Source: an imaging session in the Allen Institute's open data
# A still image passes from fast cells to slow cells in mouse visual cortex

Averaged over four thousand neurons, this patch of visual cortex seems to lose interest in a still image almost at once. Activity jumps when a new pattern of stripes appears, and 1.3 seconds later it has sunk to the level seen with a blank screen, before settling just above it. The average hides a relay. For any one pattern, about 390 cells flare and fade while about 250 others climb for four seconds or more. These slow cells are concentrated 240 to 280 µm below the surface. They are so particular about where the stripes lie that they seem to reveal movements of the eye, and when the stripes go, they hold a faint negative of them for more than five seconds.

## The circuit and the session

Primary visual cortex receives the retina's signals through the thalamus, chiefly in layer 4, which drives layers 2 and 3 above it. Many of its neurons prefer edges of one orientation. Some, the simple cells, also need light and dark in particular places, a property called phase selectivity.

One four-month-old female mouse, head-fixed on a running disc, expressed the calcium indicator jGCaMP8s in excitatory and inhibitory neurons alike, in a form held in the cell body. Eight stacked planes, each 400 µm wide and 39 to 321 µm deep, yielded 4,095 cells, sampled 9.5 times a second. Responses below are fluorescence changes in percent of baseline, usually given relative to the level on the opening grey screen.

This was the opening stage of training for a change-detection task, in which the mouse need do nothing (Groblewski and colleagues, 2020). For 30 minutes a stationary grating filled the screen. Every 5.8 to 11.7 seconds it switched between vertical and horizontal, 241 times in all, and a free drop of water followed about 0.15 seconds later. Which was vertical is taken from the usual convention for grating angles. Each orientation came in two versions, rotated 180° from each other, which for this kind of grating should swap the black and white bars. Grey screens came before and after, and a short film closed the session.

The mouse ran for 85% of the grating period. She licked after 119 of the first 120 changes, then stopped at about 16 minutes and licked after only 10 of the last 105. The same images were therefore seen with and without drinking.

## Two sets of cells share each image

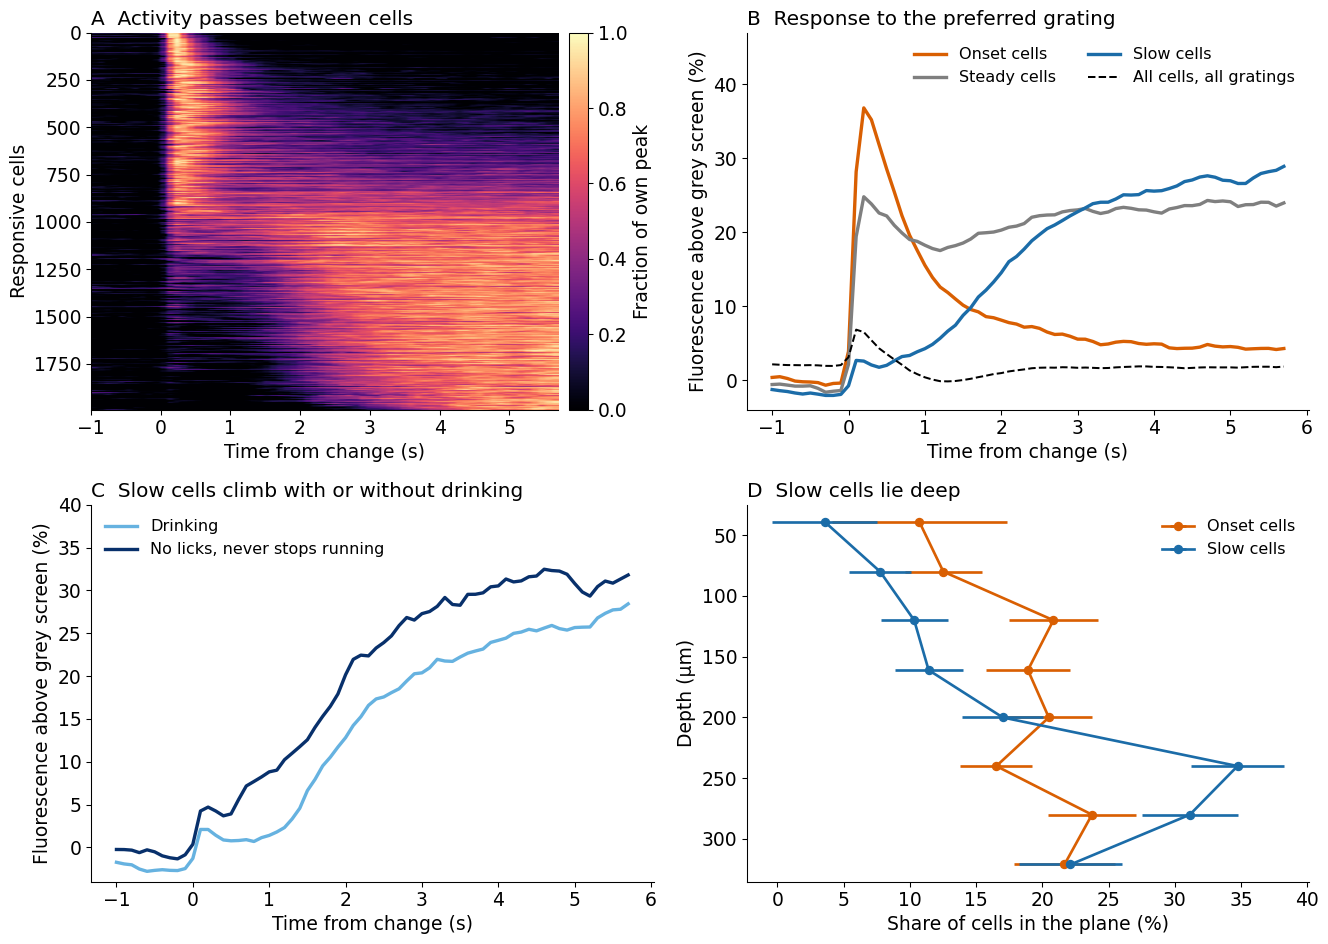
Nearly half the cells, 1,969, responded by at least 10% to one of the four gratings. Judged on each cell's best grating, 781 were onset cells, more than twice as active in the first 0.6 seconds as at 3.5 to 5.5 seconds. Another 808 were slow cells, with the reverse ratio, and 380 were steady. Onset cells more often answered several gratings, so they outnumbered slow cells for any single image. The names divide a continuum, but a cell's place on it was stable: 83% of slow cells identified on half the trials were slow on the other half, and only 1% became onset cells. Panels A to C show trials that played no part in sorting the cells.

Onset cells began to respond about 50 ms after a change, peaked at 37% at 0.2 seconds and were down to about 5% by four seconds. Slow cells stood at 4% after one second, 15% after two and 27% after five. On the longest presentations they reached 31% in the eighth second, although once the mouse had stopped drinking they levelled off by the fifth. The median slow cell took 1.8 seconds to reach half its late level. Of the most active tenth of the population just after a change, only 27 to 34% were in the most active tenth a few seconds later, whereas the same moment on different trials gave an overlap of 79 to 90%.

The climb is not simply the sluggishness of the indicator, because the same cells lost half their signal within about 0.2 seconds of their grating's departure. Nor is it background glow, since the cell bodies brightened over 30 times more than the tissue around them. A more serious rival is behaviour. A mouse that brakes to drink and then speeds up could produce a ramp, because running amplifies visual responses. Running did matter: when the mouse was nearly still, slow cells tuned to horizontal stripes gave about half their running response. Yet on changes with no licks and uninterrupted running, at 31 cm/s early and 32 cm/s late with only a brief dip, slow cells still rose from 4% to 31%. Drinking trials showed a later start, but the climb needed neither licking nor sustained acceleration.

Other work offers a mechanism. With drifting gratings, Heintz and colleagues (2022) found that as many layer 2/3 pyramidal cells gain strength over ten seconds as lose it. They traced the gain to fading inhibition from somatostatin interneurons and the loss to growing inhibition from parvalbumin interneurons. The present session shows a similar split with an image that does not move. A reasonable guess is that each change recruits inhibition, and that slow cells emerge as it fades.

Larger onset bursts, however, did not hold the slow cells back more (correlation 0.12, not significant). Part of the delay might also come from having just seen another grating. Only the very first grating appeared from grey, and its slow cells jumped promptly by 12 percentage points, against a median of 3 on its later appearances. But the whole population's response was also about three times its usual size, so this single, novel event cannot settle the matter.

## Slow cells gather in the lower planes

Onset cells were spread fairly evenly, making up 18% of cells at 80 to 161 µm and 20% at 240 to 280 µm. Over the same span, slow cells tripled from 10% to 33%, before falling to 22% at 321 µm (panel D above). In the sparse top plane, presumably layer 1, only 17% of cells responded strongly at all.

Responsiveness in mouse visual cortex is known to rise with depth (O'Herron and colleagues, 2020). Here most of that rise came from cells that a brief flash would probably miss. Larger signals at depth do not explain it. Among cells with responses of similar size, slow cells were outnumbered by onset cells 69 to 106 in the upper planes, and outnumbered them 189 to 118 in the lower ones.

The peak probably lies in lower layer 3 or at the top of layer 4, although layers were not marked. Cells there may receive more of the sustained input that the thalamus can supply. That is a guess, and it does not explain the decline in the deepest plane.

## The lasting code is sparse and tied to the position of the bars

Late in a presentation, about 7% of cells stood more than 20% above their grey-screen level, compared with 2.5% during the grey screen itself. The most active tenth produced 64% of the activity inferred from calcium events, much as on grey (62%), so the grating left the cortex about as sparse as it found it. Slow cells climbed through both more and larger events. Their median rate went from 0.7 per second on grey to 1.9 late in the preferred grating, and event size roughly doubled. These events are not single spikes, so the rates are only relative.

What the cells signalled was more specific than orientation. In the late period, 61% of all cells distinguished the two versions of the horizontal grating. Slow cells that preferred one version gave 26% to it and −2% to the other. The typical such cell responded on 63% of showings of its own version and 3% of showings of the other. Across the population, the two horizontal versions evoked unrelated patterns (correlation −0.04), about as different as horizontal and vertical. Ten cells drawn at random identified the version on 93% of held-out trials.

This is the behaviour expected of simple cells, for which swapping light and dark turns the best stimulus into the worst. The preferences were finely intermingled. Cells within 40 µm of each other across the cortical surface shared a preferred horizontal version 52% of the time, against 50% by chance.

## Vertical stripes slip around a ring

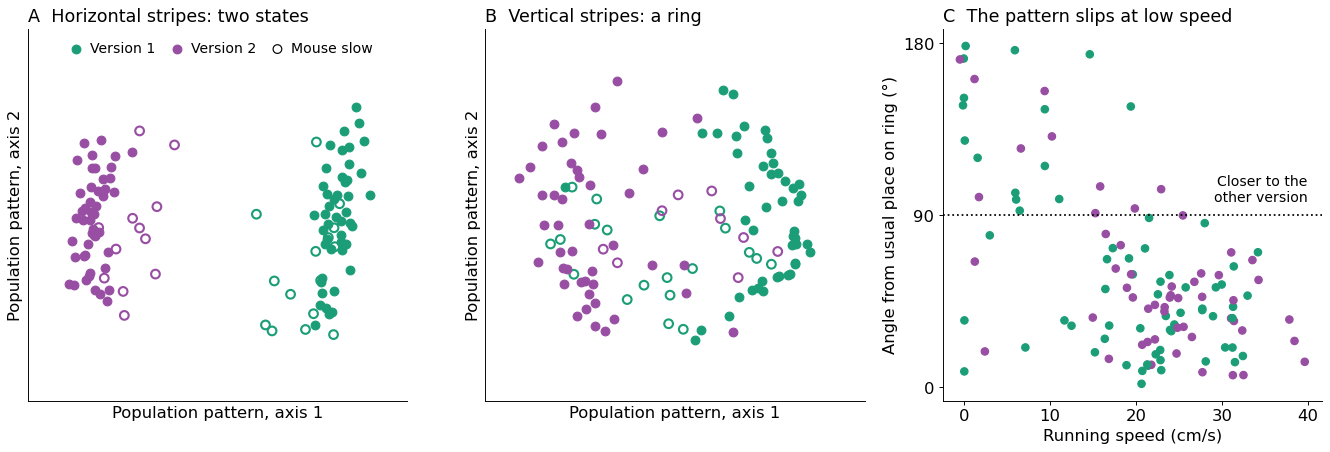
Each dot in panels A and B is the late population pattern for one presentation, placed along the two directions in which those patterns varied most. Horizontal gratings produced two clean states, and the version was read correctly on all 120 presentations. Vertical gratings produced a rough ring. Their two versions usually sat on opposite sides, 175° apart, but single presentations could land almost anywhere around it. Only 27% of cells distinguished the vertical versions on average.

The scatter was not measurement noise. Two separate sets of imaging planes agreed on each presentation's place on the ring to a median of 3°. Cells at different depths were reporting a shared variable that the stimulus label did not contain.

That variable followed behaviour. When the mouse ran faster than 15 cm/s, only 5 of 91 vertical presentations landed closer to the wrong version. When she was slower, 20 of 29 did, and the separate planes still agreed to 5°. The cortex often responded to one vertical grating as though it were the other. Slow trials were commonest early in the session, but the link with speed remained after allowing for time. Horizontal gratings on slow trials gave weaker patterns and were never confused.

The likely cause is eye position. Head-fixed mice move their eyes mainly sideways (Meyer and colleagues, 2020). A sideways shift slides horizontal stripes along themselves and changes little. It carries vertical stripes across each receptive field, and because stripes repeat, phase-selective cells should trace a circle.

This account predicts that a quick eye movement will act like a new image. On 38 clear occasions, vertical-preferring onset cells burst together although nothing had changed on the screen. Across those bursts, the pattern in the remaining cells moved a median of 41° around the ring, against 17° at other moments of similar running speed. No eye measurements were available, so gaze remains an inference. If it is right, much of what looks like unreliability in these cells is an accurate report of a shifted retinal image.

## The last image leaves a negative

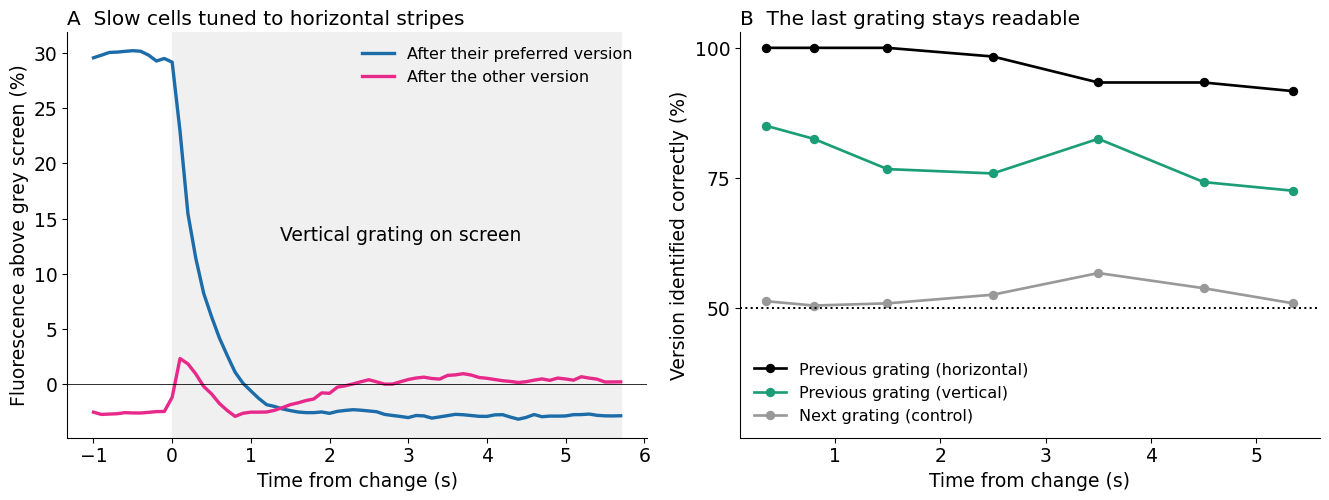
The cortex did not start afresh at each change. While a vertical grating was on the screen, the population revealed which horizontal version had preceded it on every held-out trial for the first two seconds, and on 92% of trials after five seconds. A previous vertical version was read less well, at 72%, as expected if vertical stripes slip on the retina. The upcoming grating, which the cells could not know, gave 50 to 57%. Running speed carried no information about the previous horizontal version.

Leftover calcium cannot explain the lasting trace, because its sign reversed after about 1.3 seconds. Slow cells that had just been driven settled 2.8% below their grey-screen level. After the opposite version, the same cells settled 0.5% above it. The difference had this direction in 79% of 523 cells and was about a tenth the size of the original response. It grew modestly with the length of the previous exposure (rank correlation 0.27).

History weighed more heavily on the onset burst. Onset cells tuned to vertical stripes responded with 46% after the horizontal version that suited each of them and 19% after the other, although the new image was identical. About half favoured each predecessor, so the effect largely cancelled in their average. For many of them, the effective stimulus was a particular transition. This makes sense because each switch brightens some patches of screen, darkens others and leaves the rest alone, in an arrangement set by both gratings.

The lasting trace resembles a negative afterimage, in which adaptation to local light and dark leaves a reversed copy of the scene. It was not confined to the cells that had just fired. About 590 cells did not distinguish the two horizontal versions, and nearly all of them barely responded to either, yet together they revealed the previous one on 91% of trials, seconds later. Adaptation earlier in the pathway, perhaps in the retina, would do this, as could input from adapted neighbours in the cortex. Nothing here shows that the mouse perceived or used the trace.

## The handover comes later while the mouse drinks

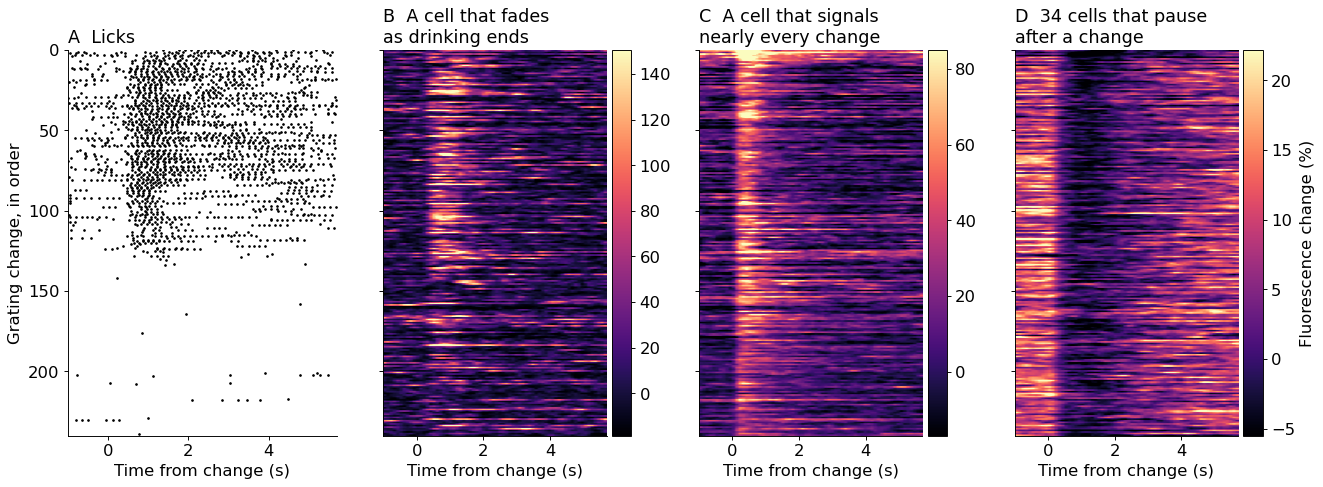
The end of licking was abrupt (panel A), and the lasting visual code barely registered it. The late pattern separating the horizontal versions correlated at 0.91 between the drinking and non-drinking periods, compared with 0.98 between interleaved trials. The onset burst fell from 35% to 29%, but was 33% on the later trials with uninterrupted running.

The timing of the handover did change. Between 0.6 and 2 seconds after a switch, slow cells gave 6% in the drinking period and 13% afterwards, because their climb ran about half a second late while the mouse drank. She braked to drink, and at similar running speeds the gap narrowed to 10% against 13%.

Taken one by one over the same interval, 33 cells responded reliably more during drinking and 112 responded less, together 3.5% of the population. Allowing for running speed removed about a third of the difference in such cells. One of the clearest, at 200 µm, gave 39% while the mouse drank and 13% afterwards (panel B). It looks like a reward cell, but on the grey screen it also tended to become active when the mouse slowed. Braking can therefore account for part of the apparent reward signal in this patch. Thirst, elapsed time and licking changed together, so the remainder may or may not reflect reward.

## A few cells mark every change

Twelve cells stayed elevated for a second or two after a switch to any of the four gratings. One, at 80 µm, rose after 236 of 240 changes, whether or not the mouse drank (panel C). Such broad tuning would suit an inhibitory interneuron that pools its neighbours' activity.

Another 34 cells did the opposite and paused after a switch to any grating (panel D). Shifting the change times at random produced no cells of either kind. The pausing cells dropped by about 12 percentage points, reached their lowest at 1.2 seconds and were half recovered at 3.2 seconds. The pause was about as deep when the mouse ran on without licking, although water still arrived with every change, so its trigger need not be visual. Thirteen of these cells lay in the top two planes, which held only 14% of all cells.

Their position and behaviour recall VIP interneurons, which are common in the upper layers and can be suppressed by high-contrast gratings (Millman and colleagues, 2020). The likeness is partial, because late in a presentation these cells stood about 6% above their grey-screen level with the grating still in view. Since VIP cells inhibit somatostatin cells, a pause in them could permit a wave of inhibition after each change, and their recovery could release the slow cells. The timing fits loosely, but no cell here was identified by type, and both groups could simply be following the same input.

## What the session adds

In this one mouse, the upper layers of visual cortex kept a precise description of a motionless image for as long as it was shown, at little cost in average activity. Onset cells reported what had just changed. A largely different and deeper set built up a report of what was still there, mixed with a weak negative of what had gone before. The handover was present during drinking and, a little earlier in each presentation, after drinking stopped, which suggests that it is ordinary visual machinery on which later training must build. Experiments that show each image for a fraction of a second would see mainly the first half of it.

